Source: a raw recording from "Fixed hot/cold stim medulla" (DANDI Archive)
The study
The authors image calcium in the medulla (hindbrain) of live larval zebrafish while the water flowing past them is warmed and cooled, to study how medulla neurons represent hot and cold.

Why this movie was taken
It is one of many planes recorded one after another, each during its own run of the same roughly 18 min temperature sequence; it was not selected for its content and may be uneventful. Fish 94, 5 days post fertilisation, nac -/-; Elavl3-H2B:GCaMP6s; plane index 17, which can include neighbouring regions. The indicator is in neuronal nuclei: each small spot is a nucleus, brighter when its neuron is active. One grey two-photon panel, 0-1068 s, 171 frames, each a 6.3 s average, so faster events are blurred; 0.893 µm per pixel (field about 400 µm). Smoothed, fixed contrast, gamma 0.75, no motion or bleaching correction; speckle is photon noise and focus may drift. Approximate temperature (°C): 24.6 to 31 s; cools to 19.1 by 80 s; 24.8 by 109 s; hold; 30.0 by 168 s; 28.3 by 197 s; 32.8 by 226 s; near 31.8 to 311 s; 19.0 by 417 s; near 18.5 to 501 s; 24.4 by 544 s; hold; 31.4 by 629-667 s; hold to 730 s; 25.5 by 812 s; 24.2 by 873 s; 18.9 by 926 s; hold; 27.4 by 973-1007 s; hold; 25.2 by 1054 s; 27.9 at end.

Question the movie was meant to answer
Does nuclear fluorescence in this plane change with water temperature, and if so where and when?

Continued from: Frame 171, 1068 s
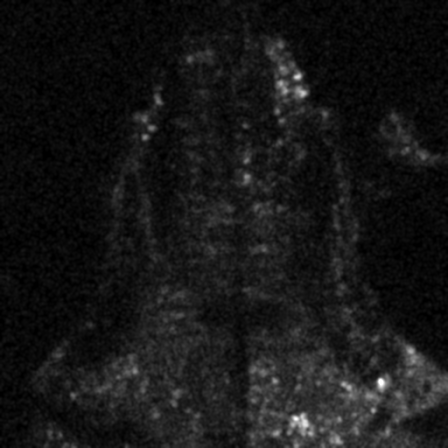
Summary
Neurons of this larval zebrafish hindbrain carry nuclear GCaMP6s, which turns firing into a slow calcium signal. In other work, trigeminal neurons relay water temperature to such cells. Here, cooling was the reliable stimulus. Paired medial clusters brightened in the first cooling (44-75 s), the second (371-396 s) and the cooling from 873 s (898-917 s), usually more on the dense caudal group's side. In the medulla, the dense caudal group and its counterpart responded each time too: from 57 to 75 s, from 339 to 421 s, weakly at 766-810 s while the water was still warm, and from 880 to 936 s. Medial activity peaked before each ramp ended, and both populations declined in the cold holds (421-477 s, 936-961 s) to levels no higher than in the opening 24.6 °C water. A transient, adapting response to cooling is therefore likelier than steady coding of cold. Rostral neurons brightened with cooling, and a few near the edge during heating (157-170, 214, 641-660 and 1068 s). Depth shifted with temperature, exchanging nuclei, chiefly during warming.

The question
Yes, for cooling. Fluorescence rises most in the medial clusters, the dense caudal group with its counterpart, and the rostral field on the dense side. The best evidence is the first cooling: between 31 and 69-75 s the tissue stays in register while the same nuclei brighten, by about half in the dense group and roughly double in the medial and rostral groups. Unequal gains argue against cold simply brightening the indicator, and another plane of this fish shows the same cooling responses. Absolute cold alone fails, because signals fall while the water stays cold and the dense group rises at 27-28 °C. Cooling rate alone also fails: the medial clusters stay nearly flat from 311 to 364 s during equally fast cooling above about 25 °C, and the cooling at 1026-1054 s evokes little. Cooling into a lower temperature range, with adaptation, fits best but is not proven. Heat responses remain uncertain, because the rostral-edge rises coincide with abrupt changes of the imaged depth. Such a jump also inflates the step at 905 s. Most of the contrast between cold and warm periods mixes activity with focus. Behaviour was not recorded, so swimming could contribute.

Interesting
1. The medial clusters answered cooling only once the water was near or below about 25 °C, whereas the dense caudal group began to rise near 28 °C. The two groups may receive cooling input with different thresholds. Confidence is moderate to low, because depth drifted during the warm part of the ramps. Equal cooling steps from several starting temperatures, with volumetric motion correction, would test it.

2. A nucleus beside the midline, just caudal to the medial cluster, became fully bright near 21-22 °C in all three main coolings (57, 390 and 905 s) at the same registered position, and faded before or just after each ramp ended. It was also bright at 13-25 s in steady 24.6 °C water, so cold is not its only drive; a swim-related command could recruit it. Confidence is moderate. Ramps of different speeds, with tail recording, would separate temperature, rate and movement.

3. A nucleus in the rostral field on the dense side, lateral to the rostral-edge group, brightened during three heatings (151-170, 641-666 and 1062-1068 s), as did a marginal nucleus nearby. They are the most repeatable warming candidates. Confidence is low, since the plane shifted at each of these moments. Warming steps imaged as a volume would decide whether they fire or merely enter focus.

